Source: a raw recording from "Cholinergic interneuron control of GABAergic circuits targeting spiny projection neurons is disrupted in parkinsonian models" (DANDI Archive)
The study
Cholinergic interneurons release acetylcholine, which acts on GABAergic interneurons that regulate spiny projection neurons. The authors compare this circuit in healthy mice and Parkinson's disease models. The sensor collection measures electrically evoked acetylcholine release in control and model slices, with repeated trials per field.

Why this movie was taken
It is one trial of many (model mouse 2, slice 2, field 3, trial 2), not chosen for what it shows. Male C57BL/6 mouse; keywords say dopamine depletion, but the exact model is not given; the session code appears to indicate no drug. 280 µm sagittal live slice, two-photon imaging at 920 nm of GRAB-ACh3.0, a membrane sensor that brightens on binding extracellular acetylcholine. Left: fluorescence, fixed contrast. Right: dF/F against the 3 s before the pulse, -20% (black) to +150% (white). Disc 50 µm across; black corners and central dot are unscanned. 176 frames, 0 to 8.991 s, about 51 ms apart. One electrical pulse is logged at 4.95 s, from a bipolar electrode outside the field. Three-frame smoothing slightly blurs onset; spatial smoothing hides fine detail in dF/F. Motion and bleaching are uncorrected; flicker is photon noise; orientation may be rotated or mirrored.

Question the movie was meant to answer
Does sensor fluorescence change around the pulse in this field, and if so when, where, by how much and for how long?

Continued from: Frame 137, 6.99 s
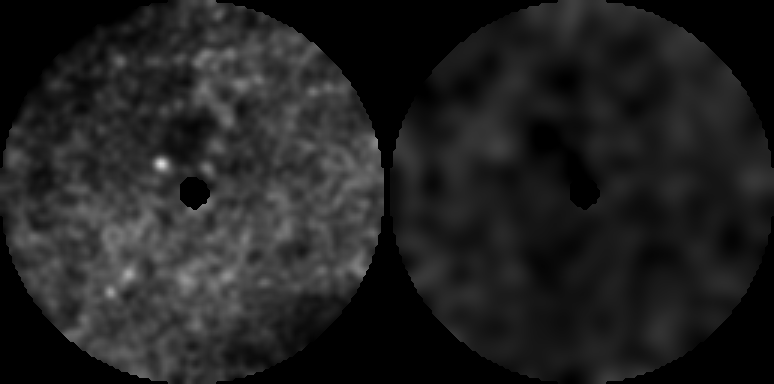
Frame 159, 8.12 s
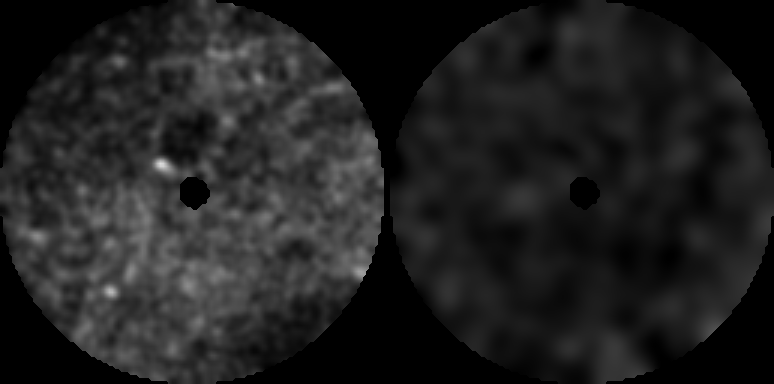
The neuropil stays at rest from about 2 to 3.2 s after the pulse, with no rebound discharge or second spontaneous event. The faint GRAB-ACh3.0 patches change place between views and are no larger than the earlier flicker. The spontaneous event near 4.26 s remains the only one seen, so its absence since the pulse cannot show that the cholinergic axons are suppressed.

The low patch beside the large gap had gone by 7.19 s, confirming it was no evidence for a pause. The field averages 2-3% below the reference, only about one percent lower than just before the spontaneous event and with no recovery. In slices, pauses after thalamic excitation last about 0.6-0.7 s when it evokes one or two spikes (PMC12187130), so this slow slide, already under way before the pulse, fits bleaching better.

The large gap is crisp again by 7.19 s and its outline varies afterward, so the focus drift I suggested at 6.99 s was probably photon noise.

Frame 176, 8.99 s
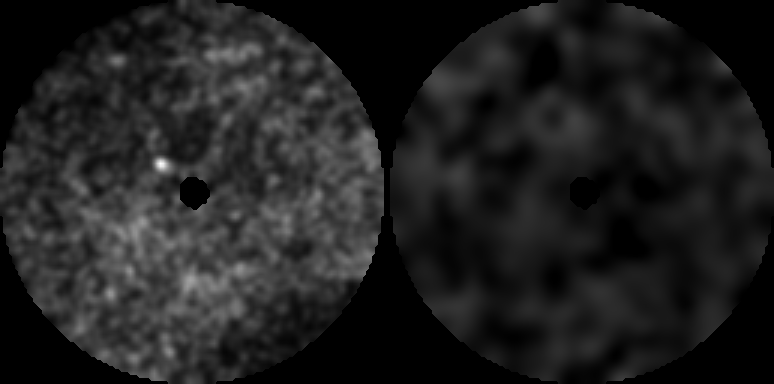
The neuropil stays at rest to the end, 4 s after the pulse, with no rebound or second spontaneous acetylcholine event. Low GRAB-ACh3.0 patches, such as one beside the large gap at 8.53 s, do not stay in place. The coarser mottling at 8.99 s probably reflects fewer frames to average at the recording's end. The offset of about 3% below the reference shows no recovery and continues the slow slide seen before the pulse, so bleaching and a reference raised by the spontaneous event explain it without a firing pause. The gap and speck hold their places, so the tissue has not visibly shifted.

In this trial, then, the cholinergic axons gave one field-wide response, cresting near 80-110% about 0.1 s after the pulse and fading to baseline within roughly 1.1-1.5 s, after a smaller local event that was probably spontaneous. These terminals can still release acetylcholine in this model slice; whether dopamine loss altered that release, or its effect on GABAergic interneurons, needs healthy slices and recordings from those cells.

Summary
Cholinergic interneuron axons fill striatal neuropil with release sites. Their acetylcholine can excite GABAergic interneurons that inhibit spiny projection neurons, while acetylcholinesterase limits its lifetime. GRAB-ACh3.0 reports the transmitter reaching sensor-bearing membranes. The neuropil was quiet until about 4.1 s. At 4.26 s a local patch brightened by roughly 30-40%, widened to 25-30 µm by 4.37 s and decayed with a time constant near 0.26 s, probably a spontaneous discharge of one or a few axons. About a fifth of its peak remained just before the pulse.

Around the 4.95 s pulse, axons released acetylcholine across nearly the whole field. The sensor crested near 5.03 s, then decayed with a time constant near 0.3 s: about half remained at 5.24 s, a quarter at 5.45 s, and none clearly by 6.1-6.4 s. This fits one brief release, followed by enzymatic clearance and ligand leaving the sensor. No rebound, undershoot or second spontaneous event appeared through 8.99 s; the slow slide of a few percent began before the pulse and is probably bleaching. The sensor cannot show whether GABAergic or spiny neurons responded.

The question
Yes: the movie clearly answers this for one trial. At 4.83 s GRAB-ACh3.0 was near baseline, apart from the residue of the local event. It rose steeply from 4.88 to 4.98 s, and crested around 5.03 s at roughly 80-110% across most neuropil, with some local values higher. The large gap, the bright speck and the dim edge beyond the small gap responded least (5.09 s), though the map damps dim tissue. About 23% dF/F remained at 5.45 s, and baseline returned 1.1-1.5 s after the pulse. Exact onset is only partly resolved: smoothing draws the rise before the logged pulse. Local peaks are noisy, and the earlier spontaneous event lies within the reference period, lowering dF/F by about 5 points where it occurred. One trial cannot show how dopamine loss alters release: field-average rises in two control recordings (about 55% and 100%) bracket this one (about 87%).

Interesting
1. A local acetylcholine event preceded the pulse (4.2-4.8 s). One axon's branches, or a few neighbouring axons, may have fired together. I am moderately to highly confident it was release: the tissue did not move, and another model recording shows a similar local event long after its pulse. Neither of two control recordings shows a clear one, but that is too few to compare. Long unstimulated recordings, with tetrodotoxin or a ligand-insensitive sensor as controls, would test this; in other work, driving one cholinergic interneuron in a slice reliably released acetylcholine detected by this sensor (PMC10611775), so paired recording could identify the source.

2. The small spontaneous and large evoked signals faded at similar rates, near 0.26 and 0.33 s in the same tissue, so acetylcholinesterase was probably not overwhelmed. Sensor unbinding alone probably does not set this pace, because evoked signals in other recordings of the study fade with time constants from 0.19 to 0.32 s. In other striatal slices a drug that inhibits acetylcholinesterase prolonged the evoked GRAB-ACh3.0 signal (PMC13449880). My confidence is moderate. Graded stimulation, partial acetylcholinesterase block and a faster sensor would test it.

3. The dim edge beyond the small gap stayed weak even at the crest, perhaps because a fibre bundle there has few cholinergic terminals. The map exaggerates this: raw fluorescence there rose by roughly 45%, about half the rise elsewhere. I am confident it is weaker but not of the cause, since little sensor plus background light could explain it. Saturating acetylcholine would test sensor capacity; staining for vesicular acetylcholine transporter and myelin would test the anatomy.

